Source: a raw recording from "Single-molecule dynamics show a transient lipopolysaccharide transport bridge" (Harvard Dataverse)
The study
The authors label one subunit at a time (LptA, B, C, D or E) of the machine that carries LPS from the inner to the outer membrane, and record single molecules in bacteria (inferred to be live Escherichia coli) by TIRF, which lights only the cell side next to the coverslip. Some recordings are for tracking, others for spot lifetimes.

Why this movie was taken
It is one of many recordings in an arabinose series (labels 0, 1, 5, 15, 30; concentrations unknown) inducing LptC(G153R), a mutant with disrupted LptA binding. This one is dose 15. Grey spots are fluorescently labelled LptC, the inner-membrane-anchored subunit; dye and tag are unknown, and the record does not say plainly whether the labelled copy is the mutant. '43min' in the file name is unexplained. No cell outlines, no stimulus during filming. 150 frames, 0.10 s apart (0 to 15.2 s), the start of a 51 s recording; 30.7 µm spot-rich crop, 0.080 µm per pixel. Smoothed, static background subtracted, fixed contrast with the brightest objects saturated; no bleach or drift correction. Spots can vanish by bleaching, blinking or leaving the lit zone; some may be dye on the glass.

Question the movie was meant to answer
How do labelled LptC molecules behave, moving or staying in place, when LptC(G153R) is induced at this dose?

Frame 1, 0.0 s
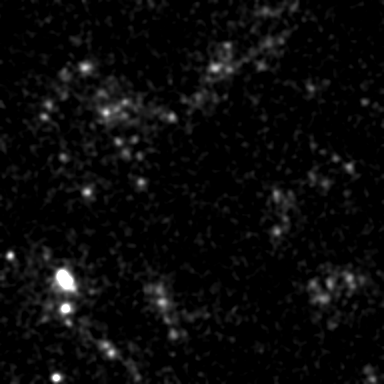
Labelled LptC marks the inner-membrane end of the machine that carries LPS to the outer membrane. In work on *E. coli*, the LptB2FG transporter uses ATP to extract LPS from the inner membrane and passes it to LptC, which is held there by a single transmembrane helix. LptC hands it to LptA, whose jellyroll domains form a bridge across the periplasm to LptD/E. A bridged LptC should be tethered to a slow outer-membrane partner, whereas an unbridged one should diffuse in the inner membrane. G153R weakens the LptC–LptA joint, so induction may free LptC. If the labelled copy is wild type, the mutant could instead compete with it for transporter.

At the start, labelled LptC appears as separate, near-diffraction-limited spots over fainter haze. Many gather in patches a few micrometres across, probably the lit undersides of single or neighbouring cells, although no outlines confirm this. The haze could be molecules moving within one exposure, or out-of-focus label. The saturated elongated object at lower left is too bright and large for one molecule, and may be a cluster, a damaged cell or dye debris. Isolated bright spots could be dye on the glass. One frame cannot separate tethered from mobile LptC; that depends on which spots hold position next.

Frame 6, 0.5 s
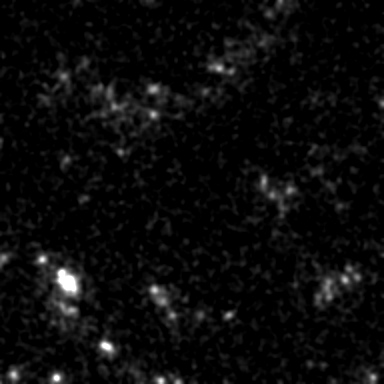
Labelled LptC is behaving as a mixed population: much of it rearranges within tenths of a second, while a minority stays put. In the upper-left patch, spots rearrange almost every frame, and few can be followed with confidence. The patches at right also reshuffle but keep roughly their outlines, as expected if LptC diffuses within the membrane of a confining cell. From other work, a single-helix inner-membrane protein would cover a few tenths of a micrometre per frame, enough to blur or change neighbours, so these are probably unbridged molecules.

A few spots hold position. One near the bottom edge stays fixed and bright throughout, which fits either LptC tethered through a bridge or dye on the glass. The isolated spot below the upper-left patch holds for 0.3 s, then drops abruptly to a faint remnant by 0.4 s. That could be bleaching, blinking or release into faster diffusion; one loss cannot distinguish them. Nor can this dose alone show that G153R caused the mobility.

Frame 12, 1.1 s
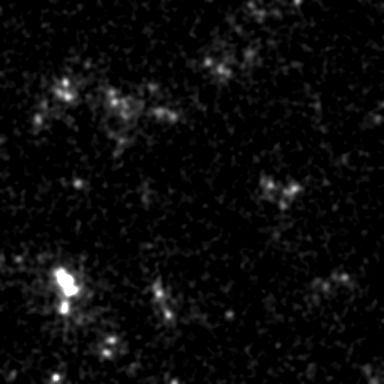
LptC's two behaviours now appear within the same cell-like patch. In the upper-left group, one spot at its right side keeps nearly the same position from 0.5 to about 0.9 s and has faded by 1.1 s, while nearby label reshuffles. Tethering through a residual LptA bridge would explain this pause, but so would transient confinement or another slow partner. The pause is less likely to be dye on bare glass than an isolated spot would be, and the fade could be bleaching or release.

Mobile LptC persists too: near the bottom, a compact bright signal changes shape and is two spots about 1 µm apart by 1.1 s, probably separate molecules in one cell rather than a complex coming apart. The isolated spot to its right vanishes, then returns at the same place, which favours blinking and warns against reading every loss as unbinding. The saturated object lengthens from about 1.6 to 2.3 µm as nearby signal condenses against it, so mobile LptC lies in or beside it; a heavily labelled cell would do this, but debris touching a cell is not excluded. The fixed bottom-edge spot remains ambiguous.

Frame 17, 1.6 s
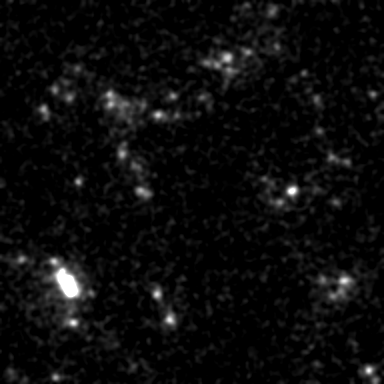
LptC now gives its clearest sign of being held in place inside a cell-like patch. In the middle-right group, one molecule stays within about 0.1 µm from 1.1 to 1.6 s and becomes brighter and more compact, while label around it reshuffles. Free diffusion would probably carry it farther in a single frame. A residual LptA bridge could hold it, but so could another slow partner. Its neighbour also stays in place until 1.5 s, then is lost by 1.6 s through bleaching, blinking or release.

Mobile LptC dominates elsewhere. Below the saturated object, label splits, blurs and refocuses about 1 µm farther away while the core stays put, suggesting a fixed cluster with mobile molecules beside it, although identity is lost during the split. The ~1 µm pair near the bottom fades by 1.4 s.

Below the upper-left patch, the spot that dropped at 0.4 s now has a successor about 1 µm from where it was lost, staying within about 0.2 µm. Blinking in place would not shift it that far, so either LptC moved while too dim or blurred to see, or another molecule of the same cell has settled there.

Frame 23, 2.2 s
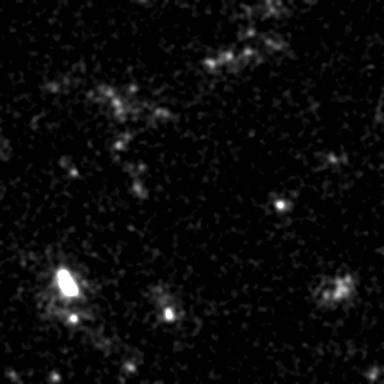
LptC occupancy shifts from one site to another within the middle-right patch. The molecule held since 1.1 s stays until 1.8 s; label then blurs between its site and another about 1.4 µm away, where a bright spot stays from 2.0 to 2.2 s. One molecule could seem to have been released and recaptured, but both sites are lit together at 1.8 to 1.9 s, so these are two molecules: one is lost while another is immobilized.

Below the saturated object, a molecule stays within about 0.4 µm and sharpens, suggesting that mobile LptC can be held for at least half a second, by LptA or another partner.

The isolated spot below the upper-left patch creeps about 0.8 µm while the bottom-edge spot stays fixed. This argues against stage drift and against the creeping spot being dye stuck to glass: it is probably slowly mobile LptC.

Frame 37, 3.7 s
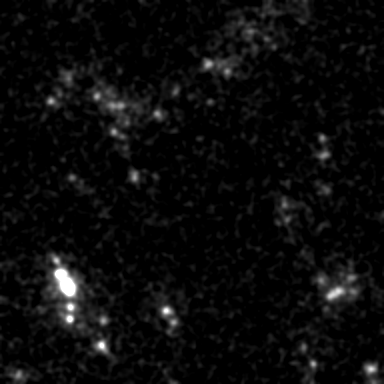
LptC stays a mixed population, and two cells now show long holds. In the middle-right patch, the molecule that settled at about 2.0 s remains within roughly 0.3 µm until 3.5 s, dimming by 3.6 s. By 3.7 s only weak, spread label remains there. In the small patch right of the saturated object, a bright LptC outlasts it, staying within about 0.4 µm from 2.2 to 3.7 s. Pauses of 1.5 s fit a residual LptA bridge or another slow partner, although wander of 0.3 to 0.4 µm could also be close confinement. Bleaching would end the first as well as release would.

Beside the saturated object, a molecule at its upper end creeps about 0.7 µm outward from 2.8 to 3.5 s, so it is loosely confined rather than tethered. Two spots sit below the object at 3.7 s, giving an array about 5 µm long, perhaps one long cell or adjoining cells.

The bottom-edge spot never moves by more than about 0.05 µm and vanishes after 3.4 s. It is far steadier than the holds in the patches, which suits dye on glass that bleached. The upper-left patch still reshuffles, as expected for mostly unbridged molecules.

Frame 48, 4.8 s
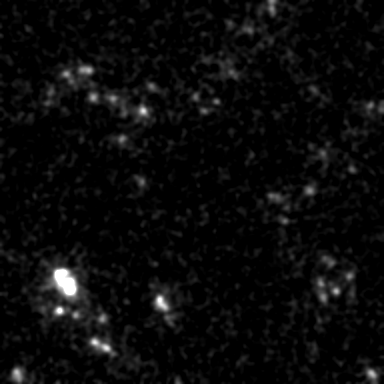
Labelled LptC beside the saturated object shows both behaviours side by side. One molecule stays within about 0.2 µm from 4.1 to 4.6 s and has dimmed by 4.8 s. A second to its right keeps its site from 3.7 to 4.8 s, apart from fading near 4.3 s and a brief neighbour at 4.1 s. Recovery at the same place suggests blinking or local replacement rather than lasting release. Both holds fit a surviving LptA bridge or another slow partner.

Farther along, a molecule appears to creep about 1 µm away by 4.4 s, then partly return, while a companion stays behind it from 4.3 s. This slow back-and-forth fits confined diffusion better than permanent tethering. The spot at the object's upper end wanders, fades after 4.5 s and is lost by 4.8 s, and the isolated spot below the upper-left patch becomes too faint to follow. In the small patch to the right, a bright LptC site stays occupied throughout.

The chain now spans roughly 8 µm, making adjoining cells or a filament likelier than one normal cell. Elsewhere, the patches keep reshuffling.

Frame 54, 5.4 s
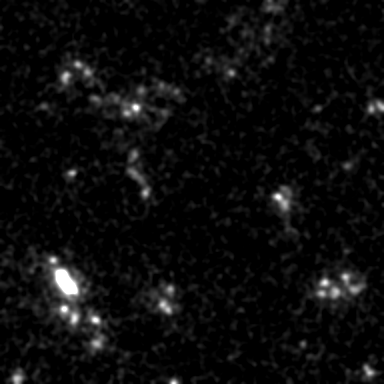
LptC near the saturated object now makes short, side-by-side holds. Two neighbours about 1 µm apart each stay within roughly 0.4 µm from 4.8 to 5.4 s, despite dimming at 4.9 s, while a third settles farther along by 5.3 s and brightens. Such confinement fits a residual LptA bridge or another slow partner. The outer pair, also about 1 µm apart, draws into one compact spot by 5.2 s and is dimmer and more spread at 5.4 s. Since two molecules can overlap below the optical limit, this need not mean binding. A tighter hold lies in the top-edge patch, where one dim LptC stays within about 0.1 µm throughout, as a bridged molecule should.

Below the upper-left patch, LptC lights up a strip about 3 µm long by 5.4 s, from one or two spots at 5.2 s. The strip fits a rod-shaped cell. The isolated LptC is separate from it, about 5 µm away: its site is empty until 5.3 s, then holds a spot again, so each probably marks its own cell.

Near the bottom, a compact signal blurs at 5.2 s and resolves into separate spots, consistent with mobile LptC.

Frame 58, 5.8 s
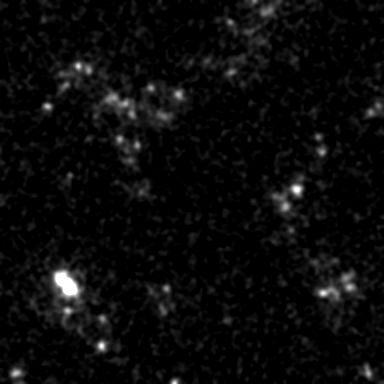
Labelled LptC beside the saturated object leaves its holds one molecule at a time. Of the two side-by-side neighbours, one is bright at 5.5 s, fades at 5.6 s and is gone by 5.7 s, while the other keeps its site within about 0.3 µm and only dims at 5.8 s. The molecule at the object's upper end edges outward by about 0.5 µm before vanishing at 5.8 s. Such staggered losses, with the core still bright, argue against a focus change but fit either bleaching or release. Farther along, spread label sharpens almost in place from 5.7 s, suggesting that mobile LptC was captured or slowed.

In the middle-right patch, one molecule holds within about 0.2 µm from 5.5 s while its neighbour appears to creep about 0.7 µm away, so tightly held and slowly mobile LptC lie side by side, in one cell or in touching cells. The top-edge patch keeps its single tight hold, still within about 0.1 µm.

The strip below the upper-left patch resolves into three spots that hold from 5.6 to 5.8 s as its far end fades. Three brief holds in one strip suggest several anchoring sites, whether LptA or another partner.

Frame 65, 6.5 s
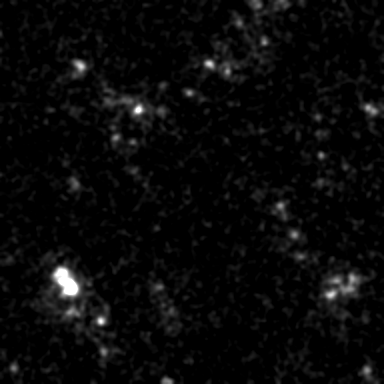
LptC keeps switching between holds and movement, and several anchoring sites persist while others empty. In the middle-right patch, the site held since 5.5 s dims around 6.1 s, then is bright again about 0.3 µm away at 6.3 s, so LptC there has neither left nor stayed rigidly in place. Its neighbour, which had been creeping, settles within about 0.1 µm from 5.9 to 6.2 s and becomes spread label at 6.3 s, through release or exchange with mobile molecules. In the upper-left patch, two neighbouring signals merge by 6.3 s and sharpen into a compact spot that stays until 6.5 s, suggesting mobile LptC was captured, by LptA or another slow partner. The tight hold in the top-edge patch ends after 6.4 s, by bleaching or release.

Beside the saturated object, the inner molecule stays within about 0.4 µm throughout. The outer one nearly disappears at 6.1 to 6.3 s, then returns near its site, which favours blinking and again cautions against counting losses as unbinding.

In the strip below the upper-left patch, one of the three spots keeps its place within about 0.4 µm, while the lowest spreads and is lost by 6.4 s. This supports more than one holding site, with unequal hold times.

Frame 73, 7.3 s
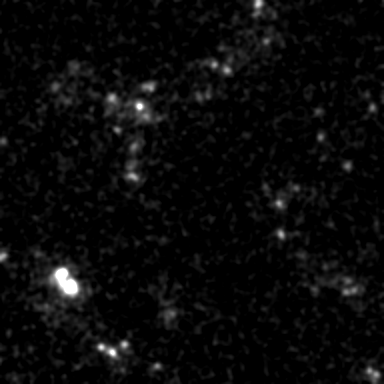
LptC now shows a capture-and-loss sequence in a small patch right of the saturated object. Hazy label condenses by 6.7 s, stays within about 0.2 µm to 7.2 s, then spreads and fades by 7.3 s. This fits mobile LptC briefly held and released, though focus or bleaching with other label moving in could mimic it.

The upper-left hold outlasts that one: its site stays within about 0.4 µm from 6.5 to 7.3 s, through dimming and broadening at 6.8 to 6.9 s. Either one tethered molecule blinked or neighbours exchanged there.

Beside the saturated object, the inner molecule fades by 7.2 s. The outer one brightens from 6.8 s, shifts about 0.5 µm and gains two neighbours about 1 µm away, so that hold looks loose.

The middle-right chain nearly empties from 6.8 to 7.0 s, then two spots return within about 0.3 µm of earlier sites, through blinking or recapture. The lower-right patch mainly dims after 6.9 s, which does not show unbinding.

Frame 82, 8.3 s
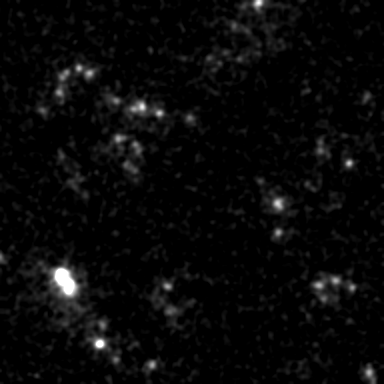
LptC holds longer at several sites here, while mobile label keeps rearranging around them. In the upper-left patch, the compact spot stays within about 0.3 µm from 7.3 to 8.0 s, then broadens as neighbours appear beside it, though a signal remains there at 8.3 s. That makes nearly 2 s of occupancy, fitting a surviving LptA bridge or another slow partner, although one molecule may have replaced another. Two middle-right sites, about 2.4 µm apart, also stay occupied for the whole interval.

Beside the saturated object, the three-spot group dims at 7.7 s. A single bright spot appears by 7.8 s, shifts about 0.5 µm and then holds to 8.3 s, probably mobile LptC being captured.

In the small patch right of that object, label refocuses near the earlier site from 7.5 s, weakening my reading of release there. The lower-right patch nearly empties at 8.0 s but shows several spots by 8.2 s, so its dimming was not simply bleaching.

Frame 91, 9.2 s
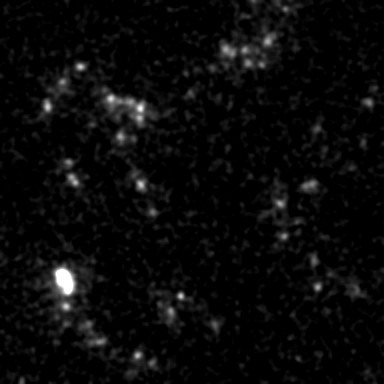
Freshly confined LptC appears in one patch as holds end in others. In the patch at the top edge, hazy label resolves into about five spots between 9.0 and 9.2 s. Mobile molecules may have slowed together, or a few may simply be momentarily in focus, so one frame cannot establish capture.

In the upper-left patch, one LptC brightens by 8.4 s and keeps its site within about 0.4 µm to 9.2 s. Below it, another holds to 8.9 s, then moves about 0.9 µm by 9.2 s, as expected if a weak tether lets go, although an exchange of molecules is possible.

Beside the saturated object, the molecule settled since 7.8 s dims and spreads from 8.8 s, through release or bleaching, while another holds at the object's lower end.

The two middle-right sites stay occupied, but the upper one nearly empties at 8.9 s and refills in place. This favours blinking or reuse of an anchoring site over lasting release.

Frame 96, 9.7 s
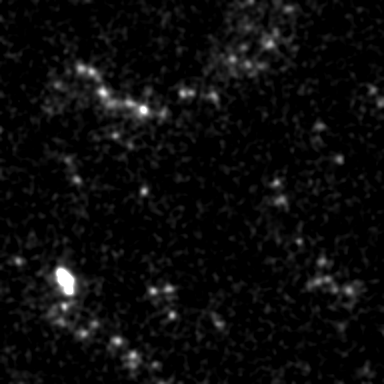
LptC held at several points along the upper-left patch now coexists with slower-moving neighbours. The uppermost spot stays within about 0.2 µm throughout; another appears beside it at 9.3 s, holds to 9.6 s, then sits about 0.3 µm closer. A bright LptC farther along remains within about 0.4 µm, whereas one between creeps roughly 0.8 µm toward the upper pair. Several residual LptA bridges, or another slow partner, could hold the stationary molecules; the creeping one looks loosely confined, though exchange could mimic its movement. The row spans roughly 7 µm, so it probably crosses more than one cell.

Beside the saturated object, label sharpens at 9.5 s and holds to 9.7 s, fitting capture. The lower middle-right site empties by 9.5 s, through release or bleaching.

In the top patch, the five-spot array thins to four at 9.3 to 9.4 s and three by 9.5 s. One of its members keeps within about 0.2 µm until 9.5 s while others shift or are replaced, so a minority was confined and the rest were probably mobile molecules momentarily in focus.

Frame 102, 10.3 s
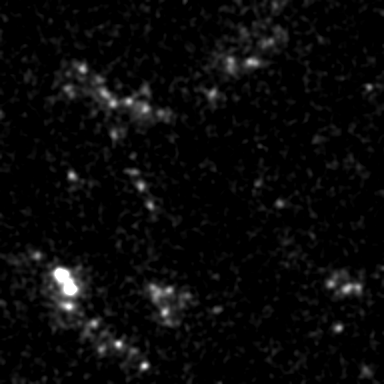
LptC now shows holds ending at some sites while others outlast them. In the small patch right of the saturated object, the lowest molecule stays within about 0.2 µm until 10.1 s, smears at 10.2 s and sits about 0.5 µm away by 10.3 s. Nearby molecules do not share that shift, so a loosened tether is plausible, as is exchange. The two spots above it dissolve into haze, then reappear near their old sites, suggesting blinking or reused anchors, perhaps LptA or another slow partner.

Along the chain beside that object, one LptC remains within about 0.3 µm throughout. Closer in, label resolves into a pair 0.7 µm apart at 10.1 to 10.2 s, then one spot between them, which fits confined molecules overlapping.

The upper-left patch's uppermost spot keeps its site beyond 1 s, while the bright one farther along disperses by 10.0 s, through release or bleaching.

The strip below regains three spots, again favouring a cell.

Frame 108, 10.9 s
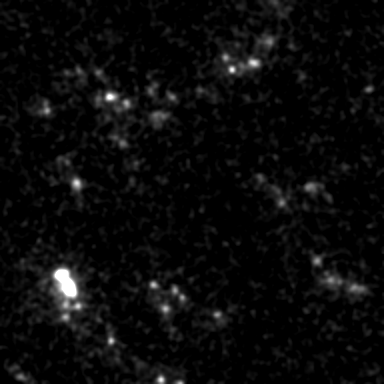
LptC pauses, then moves on, most plainly in the molecule left of the strip below the upper-left patch. It stays within about 0.2 µm until 10.6 s, then travels about 0.8 µm by 10.9 s while remaining visible as one spot. Bleaching cannot explain that, and other sites do not share the shift. A tether giving way fits, and so does exchange between neighbours. The pace needs no slow complex: single-helix proteins in the *E. coli* inner membrane diffuse at about 0.13 to 0.4 µm²/s (PMC4276291), or 0.4 to 0.7 µm in 0.3 s, so this LptC moves about as fast as a free one.

In the strip itself, smeared label condenses by 10.5 s, holds to 10.7 s and is lost by 10.8 s: apparent capture, then release or bleaching. The upper-left patch's uppermost hold fades by 10.9 s, while another LptC settles farther along from about 10.7 s and brightens.

In the small patch right of the saturated object, the lowest site stays occupied within about 0.4 µm, so its earlier 0.5 µm shift more likely reflects loose confinement or re-anchoring than full release.

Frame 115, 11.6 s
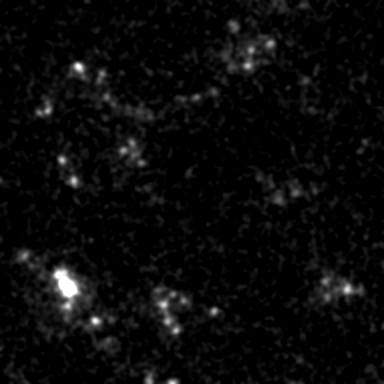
LptC re-anchors as readily as it leaves, and neighbouring holds end independently. Along the chain beside the saturated object, one molecule sharpens at 11.0 s, stays within about 0.3 µm to 11.4 s and is nearly gone by 11.6 s. A second appears faintly about 1.5 µm away at 11.2 s and brightens in place. Both are visible together, so this is two molecules rather than one hopping. Below the core, two sites about 0.8 µm apart likewise overlap before one empties by 11.5 s, through bleaching or release.

Left of the strip below the upper-left patch, the LptC that moved away by 10.9 s now stays within about 0.4 µm to 11.6 s. If it is the same molecule, it paused, moved and paused again, as expected of a weak, re-forming LptA bridge, though loose confinement by another partner fits too. A neighbour about 1.9 µm away holds more tightly from 11.2 s.

In the upper-left patch, the molecule settled since 10.7 s is largely lost by 11.1 s, a hold of only about 0.4 s.

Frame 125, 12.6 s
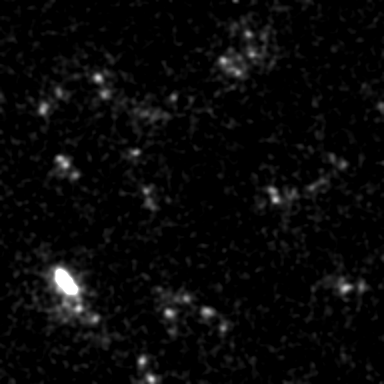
LptC again shows a short hold with a visible beginning and end. In the small patch right of the saturated object, a molecule sharpens by 11.8 s, stays within about 0.2 µm to 12.2 s and leaves only faint label by 12.3 s. Brief docking on a weakened LptA bridge would fit, but so would blinking or bleaching.

Other sites last much longer. The chain molecule that appeared at 11.2 s keeps its place within about 0.3 µm to 12.6 s despite dimming at 11.8 s, and the leftmost upper-left site stays occupied throughout. In the top-edge patch, one LptC holds more tightly, within about 0.1 µm from 12.2 to 12.6 s, closer to what a firm bridge predicts. The bright spot at the upper-left patch's top holds until 11.9 s and is nearly lost by 12.1 s, so neighbouring holds still end independently. Such unequal durations could reflect bridged and unbridged LptC, other slow partners or dye loss.

Beyond the strip's lower end, a faint pair condenses from 12.1 s and remains within about 0.4 µm. These are probably newly slowed molecules, perhaps in the same or an adjoining cell.

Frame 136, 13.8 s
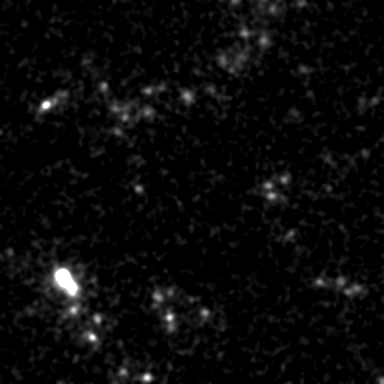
Labelled LptC in the upper-left patch passes from mobile label to several simultaneous holds. Haze at the patch's inner end resolves by 13.1 s into two spots about 1.8 µm apart. Each stays within about 0.3 µm to 13.6 s, the right one brightening and then dimming by 13.8 s. A third site just above is occupied from 12.9 s. Mobile molecules slowing onto several anchors, through residual LptA bridges or another slow partner, would produce this, although focus could contribute. The top-edge patch has the longest tight hold, one LptC staying within about 0.2 µm through 13.8 s.

At the leftmost site of the upper-left patch, label nearly disappears from 12.9 to 13.1 s. Three neighbours appear by 13.3 s, and one bright spot dominates by 13.8 s, so reuse of a site or overlap is likelier than one lasting tether.

Below, LptC left of the strip holds from 12.9 to 13.4 s, splits into faint spots and is lost. One member of the strip's lower pair outlasts its partner and keeps within about 0.3 µm from 13.1 s. Holds still end independently, by release or bleaching.

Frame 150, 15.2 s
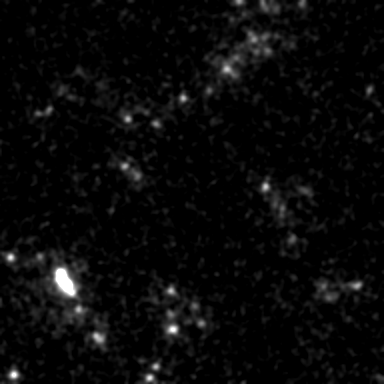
LptC still divides between holds and movement as the clip ends. Below the saturated core, one molecule stays within about 0.15 µm from 13.8 to 14.5 s and is lost by 14.7 s. Its outer neighbour becomes a pair about 0.7 µm apart, then one bright spot by 14.7 s, so tightly held and loosely confined LptC coexist there. In the small patch to the right, one site keeps within 0.3 µm until 15.0 s while a companion drifts more.

Two spots near the left edge hold within about 0.3 µm, from 14.0 and 14.5 s. Neither place is new to LptC: label at the upper one moved off by 0.5 s at the start, and spots came and went near the lower one, so LptC slowing in a cell is likelier than dye landing on glass. The strip's lower molecule wanders back and forth by up to 0.8 µm with gaps, so confinement by the cell or a loose partner fits it better than a firm tether.

Middle-right label nearly vanishes at 14.3 s and returns near an old site, through blinking or reuse. At this dose, LptC is neither all fixed nor all free; assigning that to G153R needs the other doses.

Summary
In *E. coli*, LptB2FG uses ATP to extract LPS and passes it to LptC in the inner membrane, which hands it to the LptA bridge leading to LptD/E. Bridged LptC should be nearly immobile: the inner-membrane protein TolA takes on outer-membrane-like mobility when a bridge couples it to an outer-membrane protein (PMC5852019). Unbridged LptC should diffuse. Both behaviours are present throughout. Averaged over time, the patches resolve into rod-shaped cells that LptC explores. Some molecules pause: middle right at 1.1–1.8 and 2.0–3.5 s, upper left at 6.3–8.3 s, beside the saturated object at 11.2–12.6 s, and most tightly in the top-edge patch at about 4.7–6.4 s. Neighbouring holds end independently. One LptC paused, moved about 0.8 µm at 10.6–10.9 s, about as fast as free inner-membrane diffusion, then paused again. Patches stay populated at 15.2 s, so mobile label is not exhausted. Residual LptA bridges could explain the tight holds; LptB2FG or another slow partner could explain the looser ones.

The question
At this dose LptC mostly moves or is loosely confined, and firm holding is rare. The bottom-edge spot, probably dye on glass, scatters by only 0.03 µm, whereas linked LptC typically scatters by 0.15 µm within half a second. Only about 6% of half-second stretches scatter by less than 0.08 µm here, and 4% and 9% in two other movies at this dose, against 22% and 26% in two without arabinose and 25% in one at dose 1. Spots of matched brightness show the same contrast. The comparison suggests that inducing LptC(G153R), a mutant detrimental for growth (PMC4986956), reduces tight anchoring, as expected if fewer labelled LptC reach a bridge. It rests on few movies, and fixed dye was not excluded. The mechanism stays open because the labelled copy is unknown. Bound lifetimes are not established, because molecules overlap, blink, bleach and exchange.

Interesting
1. LptC returns to particular sites. A middle-right position is occupied at 7.3 and 10.3 s within about 0.2 µm, and a left-edge site at 0.0 and 15.2 s. Over the whole movie, however, a spot is found within 0.16 µm of an earlier one hardly more often after 3 s than after 10 s, so most returns look like chance in a crowded cell. Fairly sure that lasting anchors are not needed. Test with two-colour LptC and LptD, and fixed-cell blinking controls.

2. The saturated object is 1.6 µm long at 0.0 s, about 2.3 µm by 1.1 s, and often two-lobed afterwards, most clearly at 6.0–10.4 s (lobes 1.0–1.4 µm apart), staying bright. A heavily labelled or damaged cell is likelier than inert debris; another movie at this dose has a similar bright, changing rod. Low to moderate confidence. Test with phase contrast, viability dye and unsaturated imaging.

3. Many holds wander by 0.2–0.4 µm, such as the strip's lower molecule. In *E. coli*, inner-membrane TonB is confined within about 0.2 µm and outer-membrane FepA within about 0.1 µm (PMC5147803), so a loose pause need not mean a bridge to the outer membrane. Moderate confidence. Test with faster tracking, LptA depletion and simulated cell-shaped diffusion.

